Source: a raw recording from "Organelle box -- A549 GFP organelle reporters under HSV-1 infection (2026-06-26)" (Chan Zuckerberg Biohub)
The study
Live human lung adenocarcinoma A549 cells, each well carrying one GFP-tagged organelle marker, are left uninfected or infected with mCherry-tagged herpes simplex virus 1 at MOI 3 and imaged every 3 h on a spinning-disk confocal.

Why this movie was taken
It is one uninfected control field of the ACTB set (9 control fields, 32 infected), collected for comparison with infected wells; it was not chosen for any event. Top left: GFP-tagged ACTB (actin cytoskeleton), the archive's maximum projection, which may not span the cells' whole depth. Top right: label-free phase reconstructed from brightfield, one plane. Bottom left: viral mCherry channel, one plane; no virus was added here. Bottom right: Hoechst (DNA), one plane. Seven frames, at 0, 3, 6, 9, 12, 15 and 18 h after virus was added to the infected wells; 0.352 µm per pixel. Cells can move, divide or detach unseen between frames. Fluorescence is shown with gamma 0.7 and fixed contrast, so the brightest parts can saturate; bleaching, drift and focus are uncorrected. Fields of one well may overlap and are not independent replicates.

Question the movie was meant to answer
Without virus, what happens over 18 h to the GFP-ACTB signal, cell shape, cell number and nuclei, as a baseline for infected fields?

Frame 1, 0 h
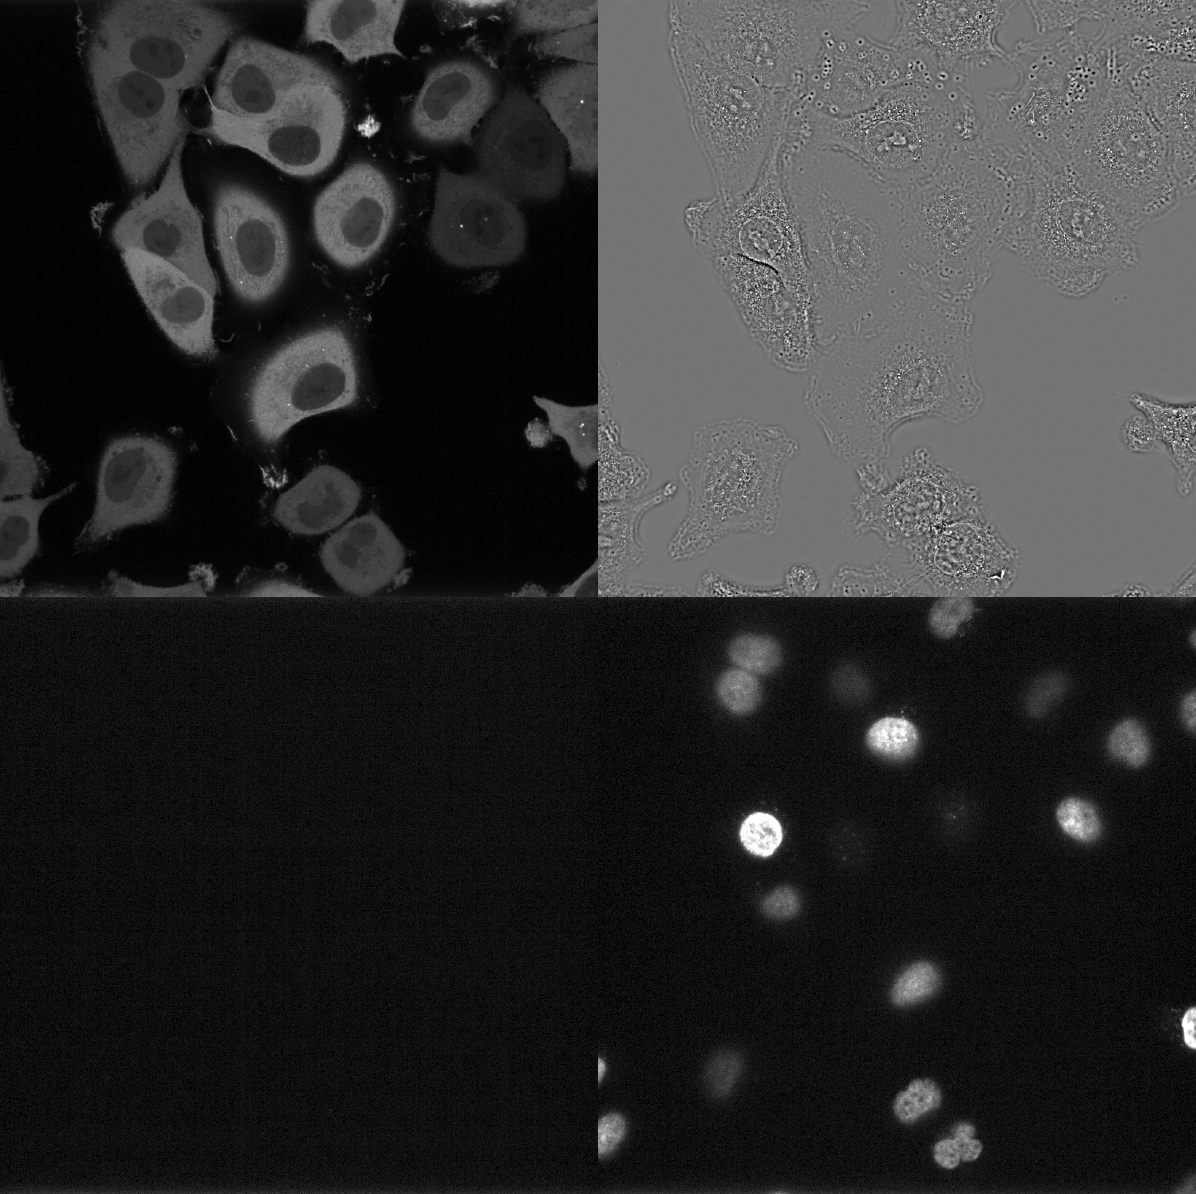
These A549 cells, a lung adenocarcinoma line, carry GFP-ACTB, which reports both monomeric actin and the filaments it builds. Cells cycle actin between these pools: polymerisation pushes out lamellae and ruffles, filaments with myosin pull on adhesions, and disassembly refills the monomer pool. HSV-1 can rearrange actin and round cells up, so this uninfected field tests what 18 h of culture and imaging do alone; the viral channel is empty, as expected.

At the start the cells are attached and well spread, in a loose patch with free substrate to move into. GFP-ACTB fills the cell bodies diffusely and is depleted from nuclei, consistent with a large soluble pool and with the exportin-6 export of nuclear actin known from other work [PMC6694222]. Few stress fibres are evident, though the projection may miss the basal layer. Phase shows thin lamellae reaching well beyond the GFP-bright bodies, where little cytoplasm lies; brighter actin tufts at some margins are probably ruffles, retraction remnants or shed fragments. Expression varies between cells.

Most nuclei are smooth ovals, but two compact neighbouring cells near the bottom have lobed nuclei, so irregular nuclei exist without virus. Two touching nuclei at upper left look like one binucleate cell in GFP-ACTB, but phase shows a boundary beginning between them, so they probably belong to two apposed cells. No mitotic figure is clear. Hoechst differs severalfold between nuclei, probably through uneven dye uptake or efflux and focal height more than DNA content.

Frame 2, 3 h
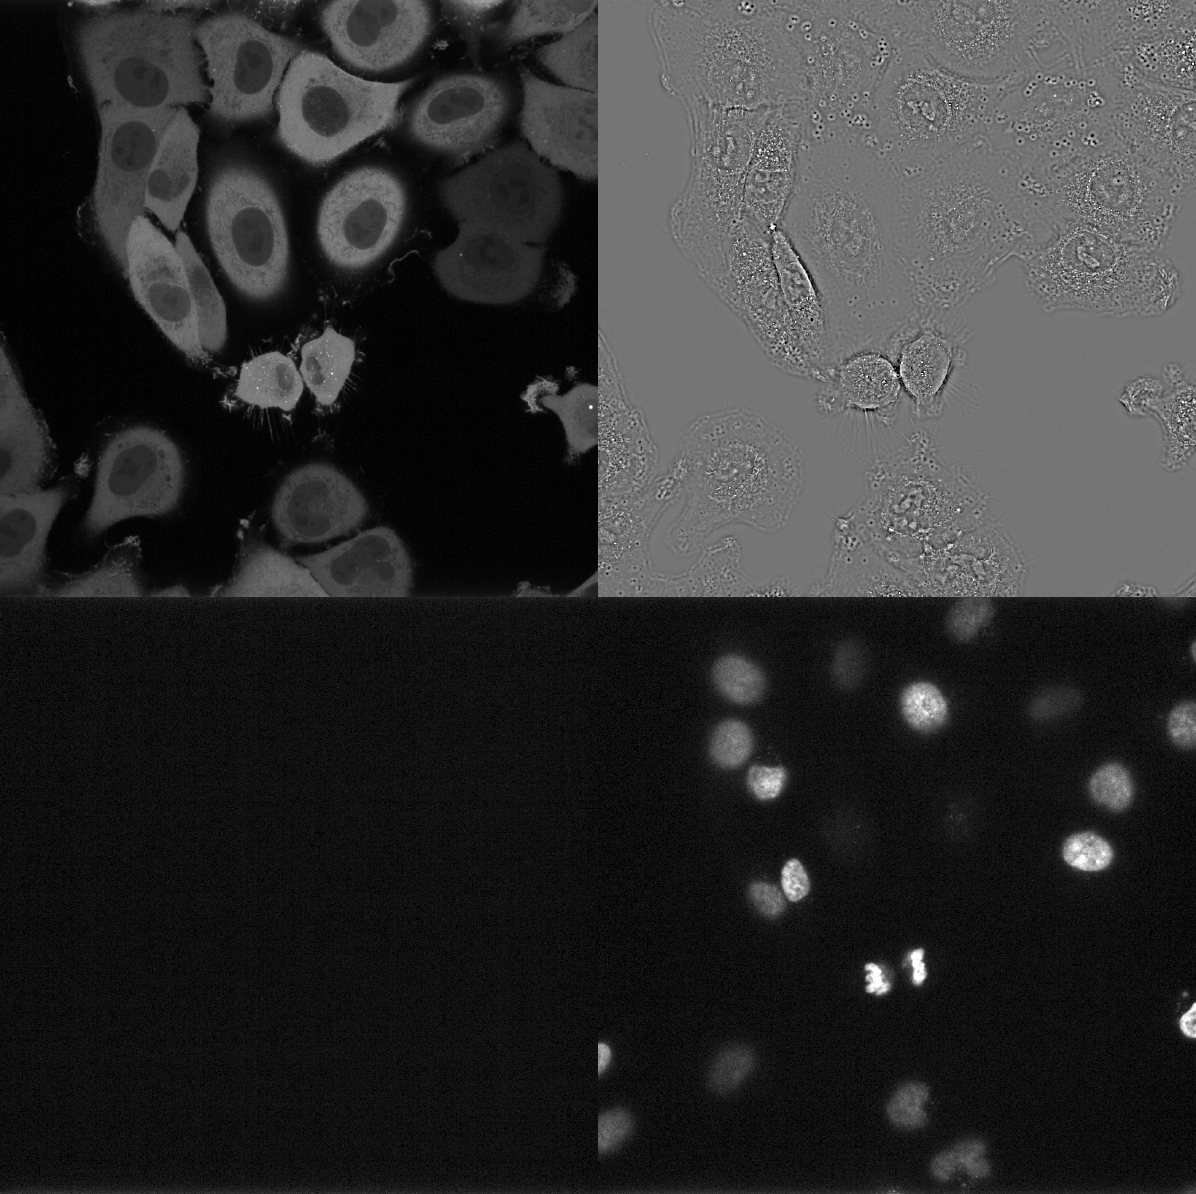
Normal proliferation dominates this interval. The large, spread central cell has rounded up and divided, replaced by two compact daughters whose Hoechst shows small, dense chromosome masses about 15 µm apart, consistent with telophase. Phase shows a cleft between the daughters, so cytokinesis is well advanced, though abscission cannot be judged. Fine GFP-ACTB-bearing fibres radiate outward, probably retraction fibres holding the former footprint; in other cultured cells daughters respread along them [PMC7614879]. The slightly brighter GFP-ACTB probably reflects thicker cytoplasm and a denser cortex rather than new synthesis, and both daughters carry bright actin puncta.

On the left, the cell with the very bright nucleus has probably divided too: two slender cells with small, bright nuclei now taper toward each other, with a phase-dense point between them that may be a midbody.

The two apposed cells at upper left have drawn apart, their nuclei going from about 15 to 22 µm. Both lobed nuclei below have enlarged, perhaps because those cells had recently divided, but neither has become smooth: in the GFP-ACTB shadow the upper one is a horseshoe around a deep cleft. The spread and rounded states here are therefore cell-cycle behaviour without virus.

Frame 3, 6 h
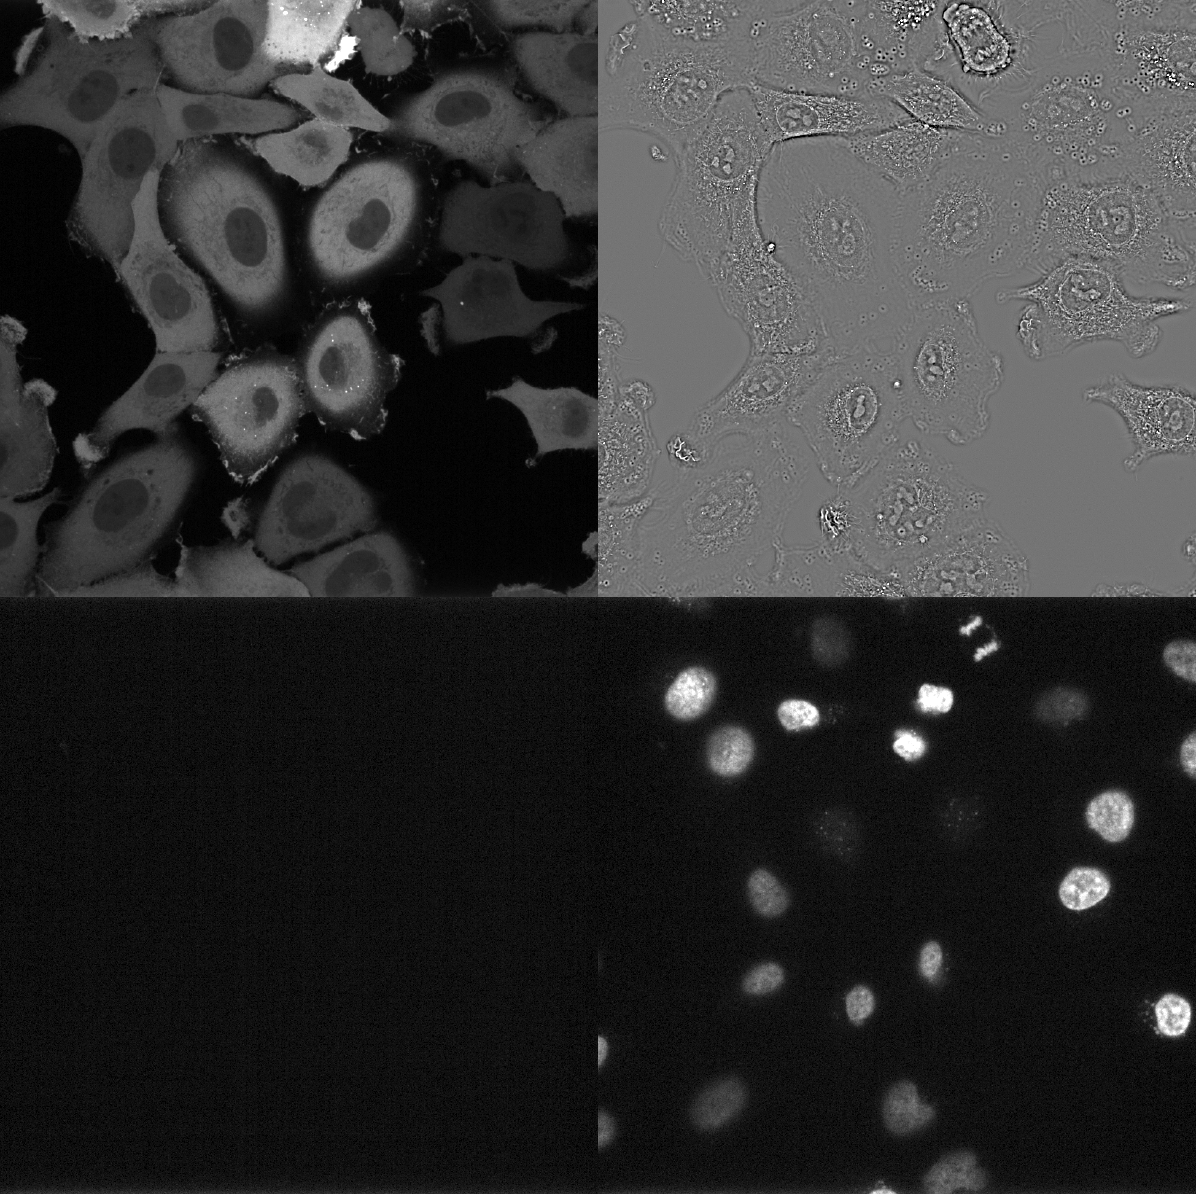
Proliferation continues, and the earlier division completes its respreading. The two central daughters have flattened within 3 h: lamellae with GFP-ACTB-rich margins have replaced the retraction fibres, and their condensed chromosomes have become small oval interphase nuclei. Actin has probably shifted from a contractile mitotic cortex to protrusive edges as adhesions reformed.

The bright polygonal cell above them has apparently divided too, leaving two compact cells with dense nuclei about 19 µm apart. Farther up, a phase-dense rounded cell is in anaphase, its Hoechst plates about 10 µm apart; a faint chain of Hoechst signal along one side joins the plates and could be lagging chromatin or a chromatin bridge. Its GFP-ACTB is diffuse and no brighter than in the spread cell that lay there at 3 h, so rounding need not raise the signal. The neighbouring saturated cell is a separate high expressor that probably moved in.

On the left, the putative daughters have moved apart, though their identities are uncertain; a persisting phase-dense point fits a midbody remnant. On the right, a spread cell has drawn in to narrow arms, so retraction occurs without virus.

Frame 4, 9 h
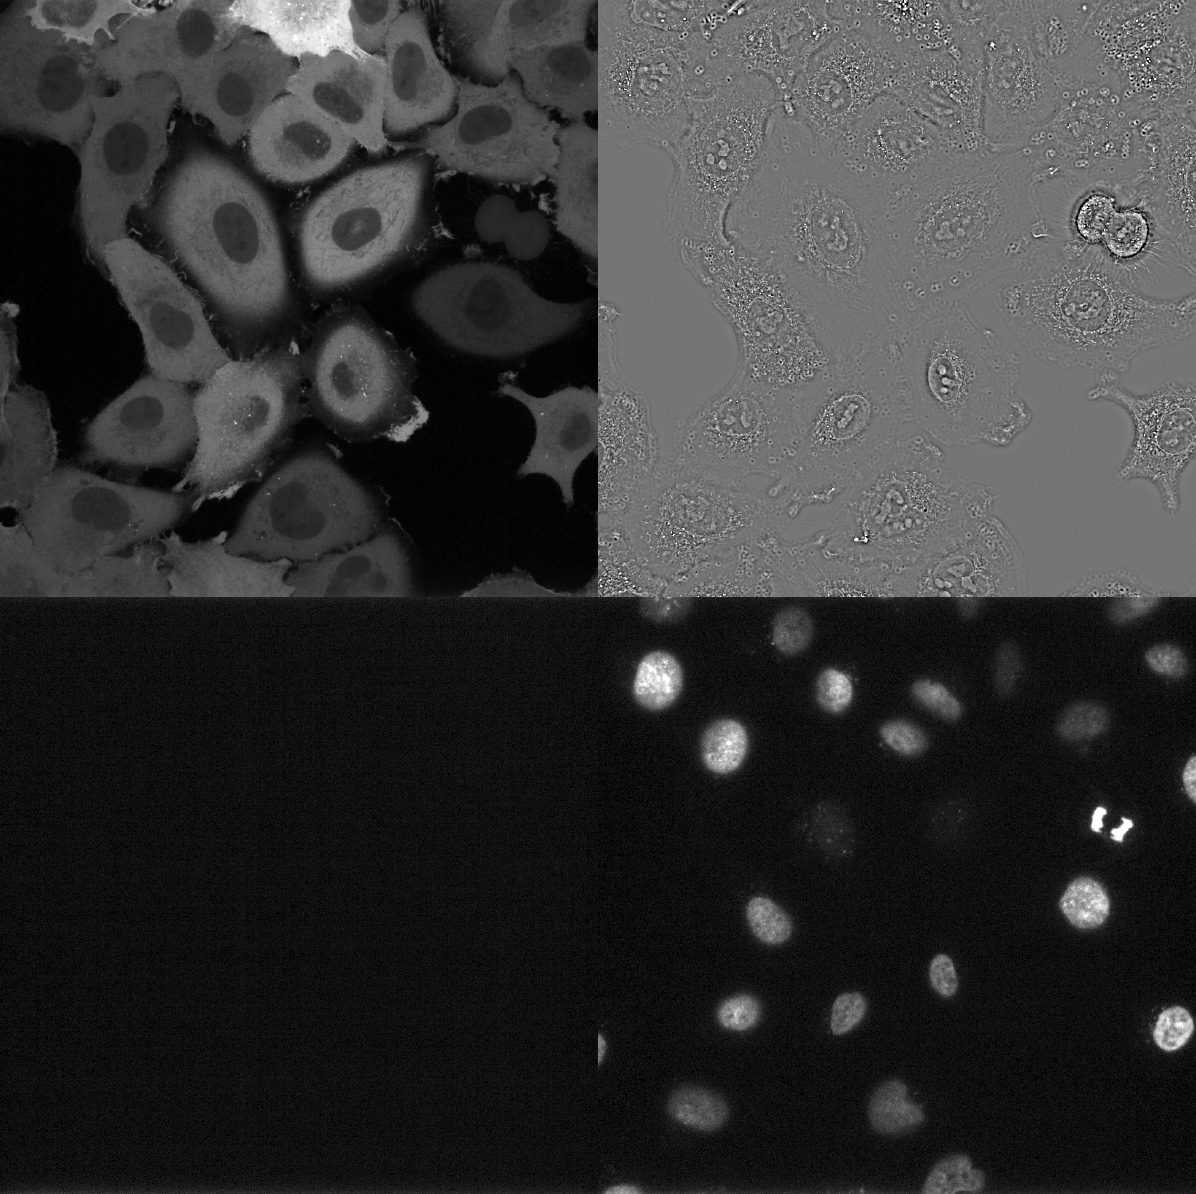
Another cell divides here. The dim GFP-ACTB cell on the right, flat with an oval nucleus at 6 h, has rounded up and is in late anaphase or telophase. Its condensed Hoechst plates lie about 9 µm apart, while phase shows a deep furrow, presumably closed by an actomyosin ring, and radiating retraction fibres. No bright GFP-ACTB ring is resolved. The cell was a low expressor before rounding, but it has not brightened, so the projection may still miss its upper cortex.

The compact daughters near the top have flattened. Their nuclei are now paler, more oval and clearly GFP-ACTB-poor, as expected once chromatin decondenses and nuclear export resumes. The 6 h anaphase cell has also finished: two spread cells with pale nuclei about 26 µm apart now occupy its place, with a phase-dense point at their border that may be a midbody remnant, so they are probably its daughters. The lower one's nucleus is elongated.

Just below the dividing cell, a cell that had pulled in to narrow arms has broadened again, so retraction can reverse. One central daughter pushes an actin-rich ruffle into free substrate. The lobed nuclei at the bottom persist.

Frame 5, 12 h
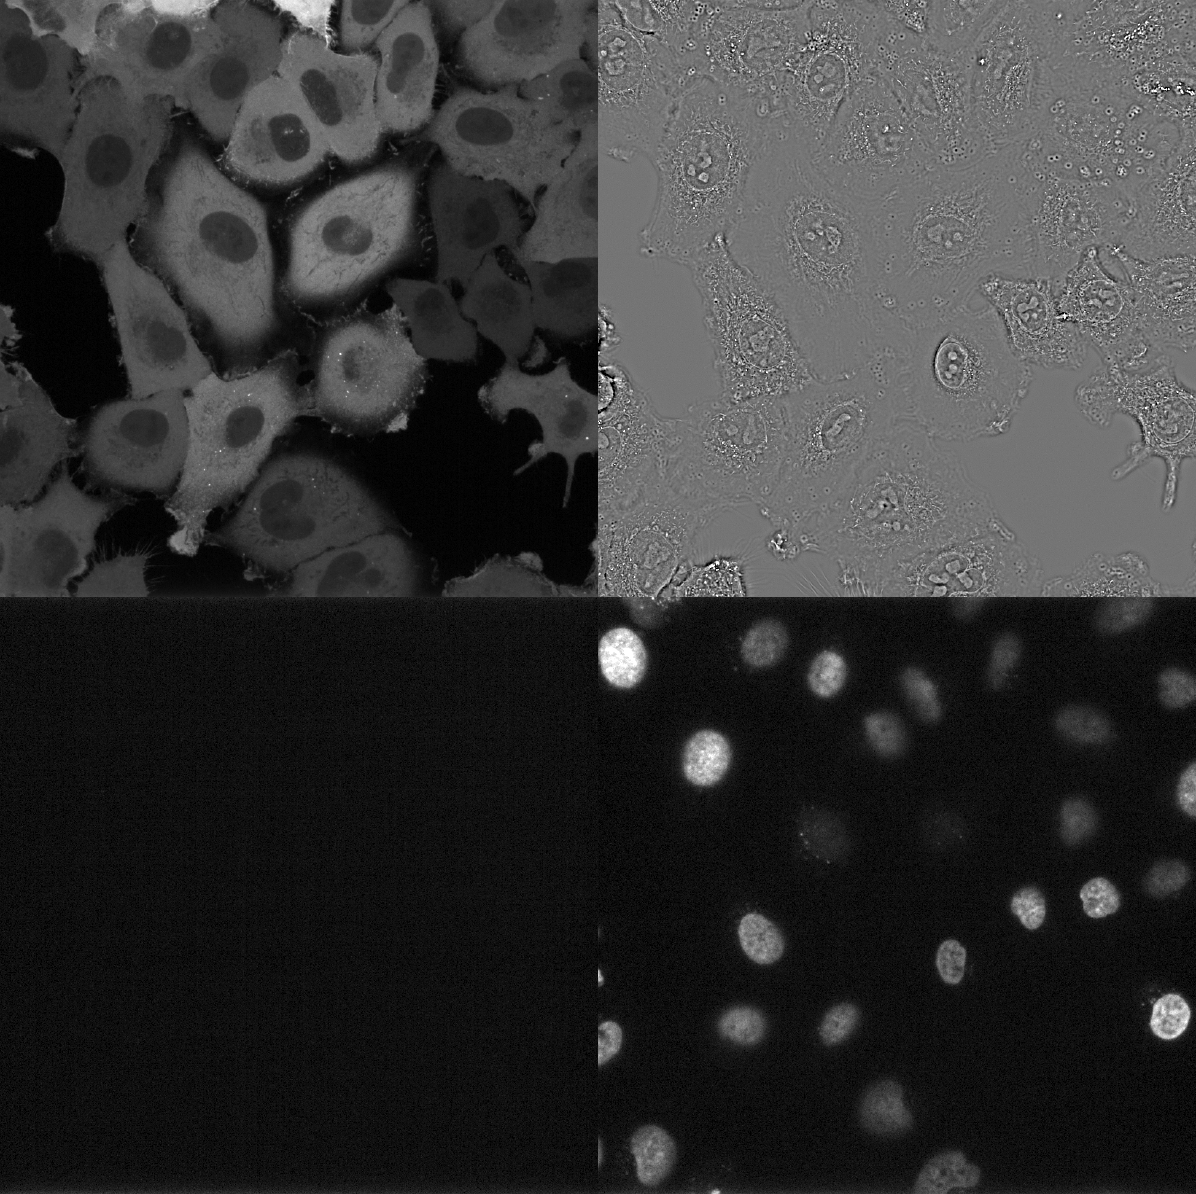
Two rounds of division have now played out on the right. The pair in late anaphase or telophase at 9 h has finished exit from mitosis: its daughters are probably the two flat, low GFP-ACTB cells with pale oval nuclei, so they lost mitotic rounding and decondensed their chromatin within 3 h. The broad cell just below them is gone, replaced by two compact, angular cells whose small, bright, slightly indented nuclei lie about 25 µm apart. It most likely rounded, divided and began respreading entirely between frames, though lineage is inferred from position and nuclear brightness.

More cells are rounding for division at the field's edges. At the bottom, a phase-dense cell has pulled in, leaving a fan of actin-bearing retraction fibres, with bright Hoechst just inside the frame; on the left, two rounded, phase-dense bodies lie about 20 µm apart, probably new daughters. Both are cut off, so their stage is uncertain.

The central daughter has drawn in most of the ruffle it pushed out at 9 h, keeping only a small actin-rich tuft, so its protrusion was transient. The right-hand cell has thinned its arms into tails. GFP-ACTB otherwise remains diffuse and nucleus-poor, and lobed nuclei persist.

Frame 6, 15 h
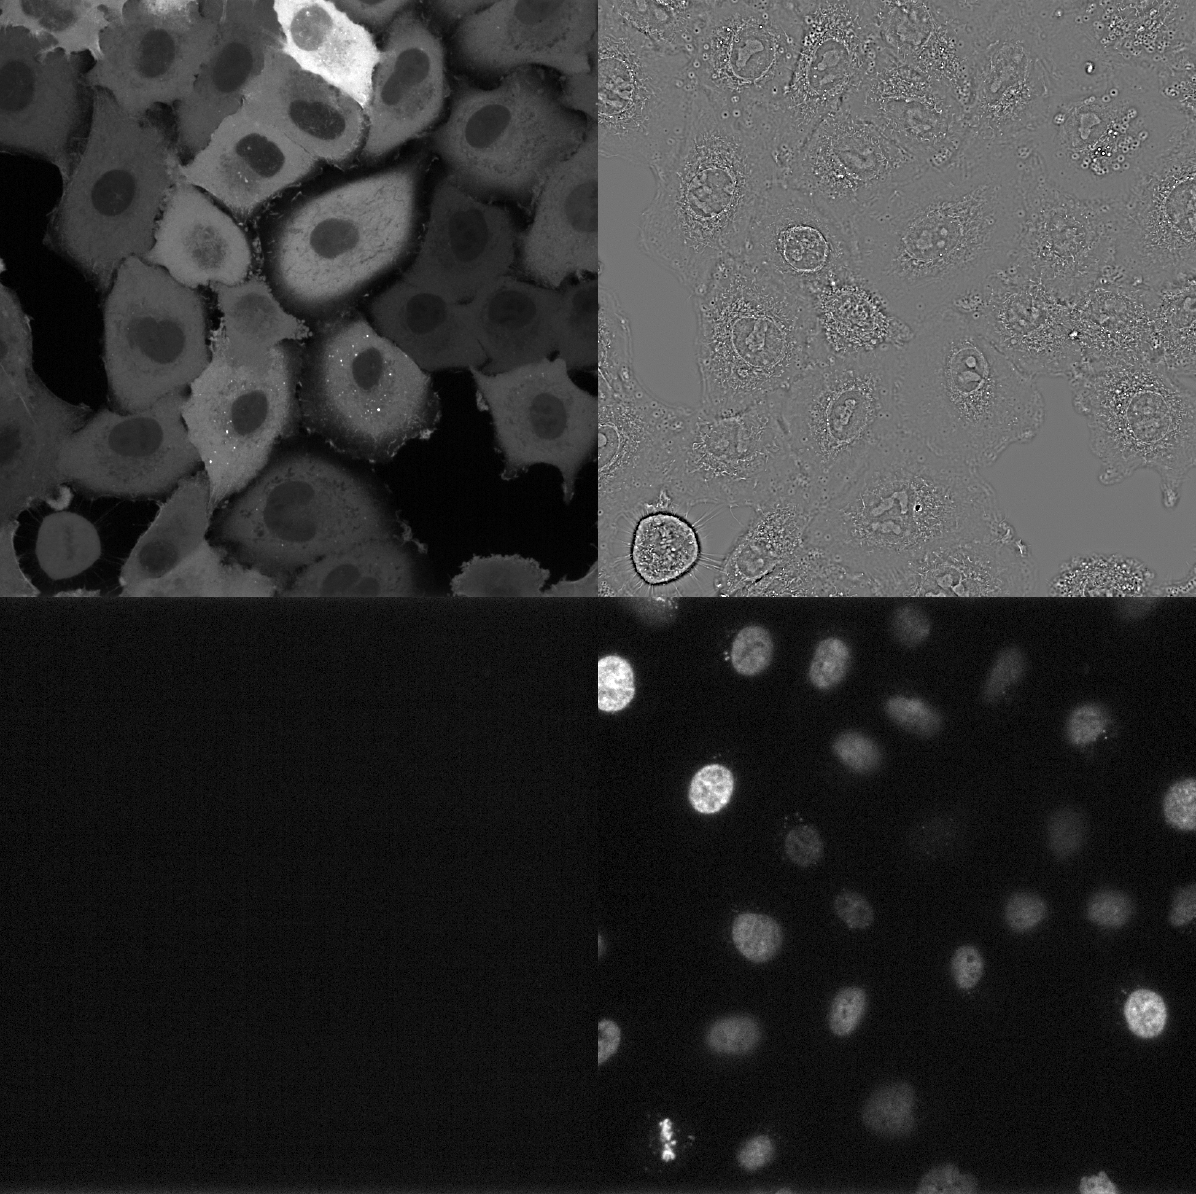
Division continues without virus, and this frame catches a cell at metaphase. At lower left, a flat cell with an indented nucleus has rounded up. Its chromosomes form a plate about 15 µm long, with a few Hoechst flecks off it, perhaps unaligned chromosomes, and fine retraction fibres still radiate to its old footprint.

The large central cell with very weak, speckled Hoechst has been replaced by two compact cells whose nuclei share that staining and lie about 29 µm apart, so it most likely divided between frames. GFP-ACTB is only weakly depleted over their nuclei, perhaps because thicker cytoplasm overlies them or export is incomplete.

The compact pair on the right has flattened, and the tailed cell has respread, again showing that retraction reverses. Both central daughters from the 3 h division still carry the GFP-ACTB puncta they have had since then, now more numerous in the right-hand one; these could be vesicle-associated actin or aggregates.

The cell that was rounding at the bottom edge at 12 h is gone, and a cell with a small nucleus beside its place may be a daughter.

